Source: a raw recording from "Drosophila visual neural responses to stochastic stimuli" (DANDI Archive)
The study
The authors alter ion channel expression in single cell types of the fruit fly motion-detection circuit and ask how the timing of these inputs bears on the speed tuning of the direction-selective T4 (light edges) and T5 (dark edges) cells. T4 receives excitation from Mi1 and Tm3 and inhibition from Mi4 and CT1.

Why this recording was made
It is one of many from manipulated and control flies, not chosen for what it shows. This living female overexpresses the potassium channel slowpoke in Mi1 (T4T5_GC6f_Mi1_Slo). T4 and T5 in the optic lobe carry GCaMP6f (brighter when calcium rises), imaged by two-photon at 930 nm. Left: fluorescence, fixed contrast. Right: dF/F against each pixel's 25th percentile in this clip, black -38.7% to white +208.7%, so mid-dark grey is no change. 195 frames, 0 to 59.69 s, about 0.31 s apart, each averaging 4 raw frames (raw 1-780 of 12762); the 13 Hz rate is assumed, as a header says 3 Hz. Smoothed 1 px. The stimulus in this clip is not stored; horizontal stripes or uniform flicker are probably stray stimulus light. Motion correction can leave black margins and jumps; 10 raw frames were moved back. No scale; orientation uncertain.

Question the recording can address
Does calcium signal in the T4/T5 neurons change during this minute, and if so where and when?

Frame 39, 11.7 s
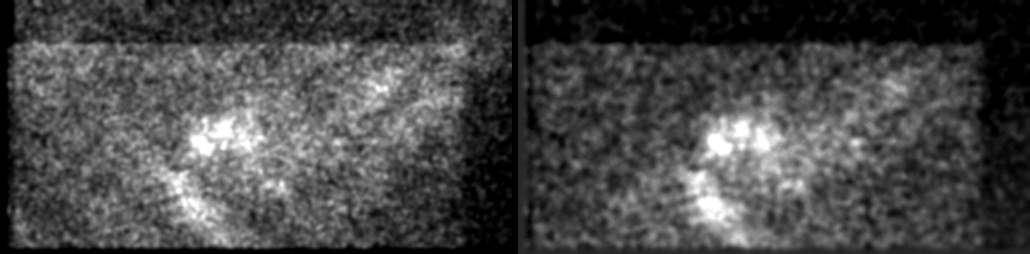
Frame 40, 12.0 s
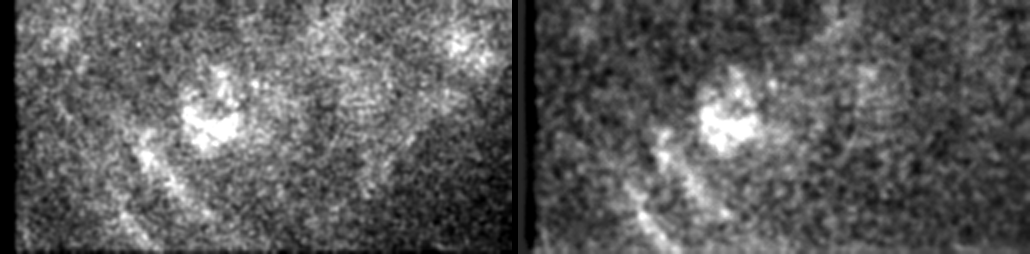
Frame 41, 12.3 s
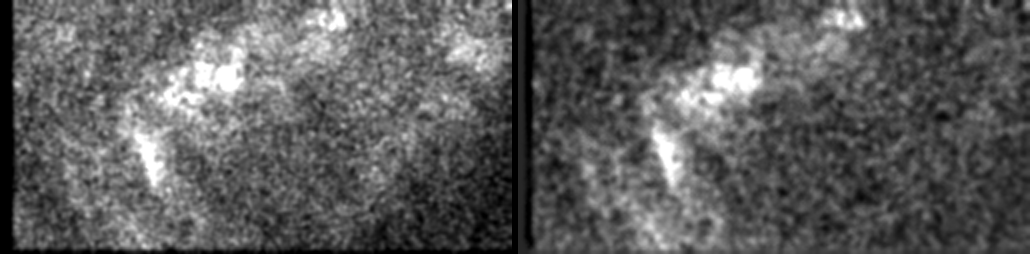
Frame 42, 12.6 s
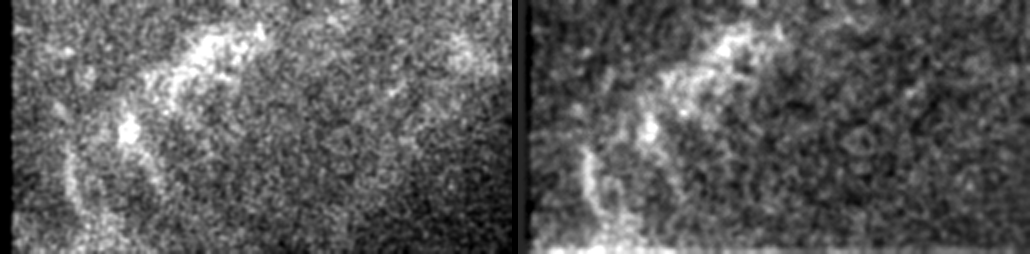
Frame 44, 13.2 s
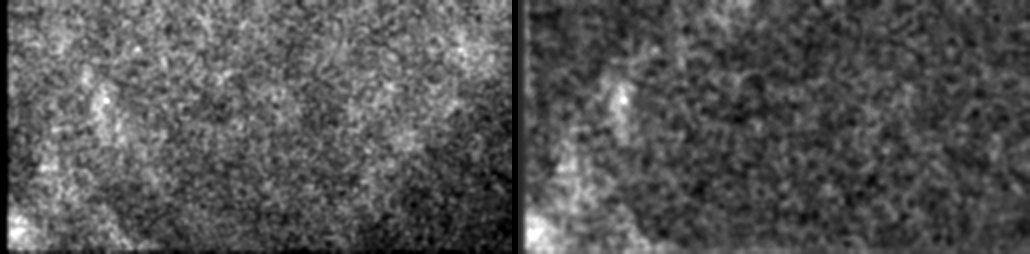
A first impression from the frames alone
The return wave is a near-exact time mirror of the first, at the same pace in both directions. Seen: similar patterns pair as 11.4 with 35.1 s (loosely), 11.7 with 34.8, 12.0 with 34.5, 12.3 with 34.2 and 12.6 with 33.8 s. Each pair sums to about 46.5 s, so the front covers the same steps at the same rate both ways, though the two waves differ in strength and fine texture. Known: opposite directions should drive different T4/T5 subtypes ending in different lobula plate layers. Inference: one edge speed was shown in two opposite directions, and either the layers are unresolved here, or the view includes dendrites or non-preferred responses. The dim hole of the ring is displaced between 12.0 and 34.5 s by very roughly a tenth of the field width. It is therefore probably not a fixed unlabelled profile, and GCaMP6f lag trailing in opposite directions could contribute.

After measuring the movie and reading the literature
Activity sweeps one way, then back, across T4/T5
In one fly's motion-detecting neurons a band of activity crosses the tissue in under three seconds and about 22 seconds later crosses back along the same path at about the same overall pace; three of five other flies clearly show the same reversal, as expected if a visual pattern was swept in opposite directions.

Two limits come first. The stimulus is not stored, so its role is inferred; and the exactness of the mirror weakens when pixels peaking in three motion-jump frames are left out (rho -0.77, OLS slope -0.69).

T4 and T5 cells form a map of the visual field, so a pattern sweeping over the screen should appear as a front of calcium sweeping through the tissue, and the reverse sweep should run that front backwards. This recording shows one such pair. The first wave (frames 37-45) starts near the foot of the oblique border and moves to the opposite side; the second (frames 109-116) retraces it. For 8 of 8 frames from 38 to 45 the best-matching wave-2 frame makes the numbers sum to 153, or 46.5 s. Over 7,453 pixels, peak times are anticorrelated at rho -0.95, with slope -1.00 (OLS) or -1.08 (RMA), and the sum scatters by 0.2 s. Twenty-four other windows give nothing like it. Sub-region slopes range from -0.62 to -0.98, so equal pace holds for the whole path only. The frames are not time-reversed copies.

The reversal repeats clearly in 3 of 5 other flies; a fourth has the right sign but is not beyond its nulls, and the fifth does not show it for this pair. Slope -1 is met in one of the three and excluded in two (-0.86 and -1.22). Nevertheless the time course of activity is clock-locked to the main movie in 5 of 5, and over five events in six flies 27 of 34 pairs have the predicted sense, 5 are undecided and 2 oppose it, both involving an event cut by the clip's end. A scripted sweep shown in opposite directions explains timing, path and constant sum together; a related T4/T5 study opens every recording with edges in four directions.

Why should cells tuned to opposite directions light the same tissue? In the main fly 70% of responsive pixels pass threshold in both waves and 2% prefer one strongly. Direction maps from independent sweeps agree in 3 of 5 flies, are undecided in one and opposite in one. In the main fly a same-direction pairing agrees equally well, so its weak pattern need not be direction. Only the Tm3-driver control shows alternating bands (28% strongly selective). Published layer-resolved selectivity is near 0.8. Mixed layers and non-preferred responses remain untested alternatives, and no slowpoke effect can be claimed from three Slo flies and two controls.

The source paper could not be opened. The finding is ordinary retinotopy under opposite sweeps.

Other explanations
1. Spontaneous or behaviour-driven wave that reverses (about 3%). Against: clock-locking in 5 of 5 other flies and repeated order.

2. Tissue movement or processing (about 4% for the whole mirror). Movement and wave frames do coincide; frames 39, 114 and 115 carry jumps, and part of the exactness depends on pixels peaking there (rho falls from -0.95 to -0.77, OLS to -0.69). Against the whole effect: responses far above noise (0.07), small residual shifts. Averaging four raw frames, 1 px smoothing and the 25th-percentile baseline cannot reverse an order, and the fluorescence panel was used with a separate baseline; averaging does limit speed precision, since each crossing spans only about 8 frames. Excerpting may have cut event H. Time-reversed or spliced copies are excluded: mirror pairs correlate at 0.48-0.66 in the left panel, against 0.43-0.48 for unrelated quiet frames, and no frames repeat. A single optical plane can make curved sheets look like rings and stripes, but not reverse them.

3. Stray stimulus light moving over the picture (about 1%). Against: curved strips and several separate sites light together.

4. Peak picking alone: excluded for the main fly by 24 null windows, not excluded for 15982952.

5. Slowpoke in Mi1 weakens direction selectivity and so makes the waves alike: not supported. Both/union overlap in Slo flies is 0.70, 0.15, 0.70, in controls 0.44, 0.49; three and two flies cannot settle it.

6. GCaMP lag in opposite directions explains the hole shift: possible, untested. Post-peak tails are 0.24/0.14 (wave 1) and 0.12/0.09 (wave 2).

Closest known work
Nearest: PMC13211874 (passages opened). T4/T5 GCaMP6f recordings 'always started by showing ON and OFF edges moving into four directions', used to select ROIs by preferred and null direction. Same: likely stimulus, cells and logic. Differs: different manipulation; no peak-time map of opposite sweeps in the passages read.

PMC5582866 (passages opened): T4/T5 subtypes project to four lobula plate layers; direction selectivity about 0.8 per layer for gratings and ON/OFF edges. Differs: layer-averaged, far stronger selectivity than these unsorted pixels.

PMC5047565 (passages opened): cardinal directions activate separate lobula plate sublayers. Differs: gratings, no reversal timing.

PMC6797552 (opening only): second optic chiasm inverts the anteroposterior axis between medulla and lobula; not tested here.

Left as new: only the pixel-wise timing plot of opposite sweeps in this dataset, which follows from retinotopy.

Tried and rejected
Local speed equality: slopes -0.62 to -0.98 by sub-region; too few frames and jumps inside the waves. Equal pace as a general rule: CI excludes -1 in 15982525 and 15983302. Repeat in 15982952: not beyond its nulls. Repeat in 15983195: absent for this pair; a later pair (D and H) is reversed at -0.75 with slope -0.57. Genotype effect on overlap: inconsistent. Direction maps: agree in 3 of 5 flies only. Hole shift: measured, weak in frame 40.

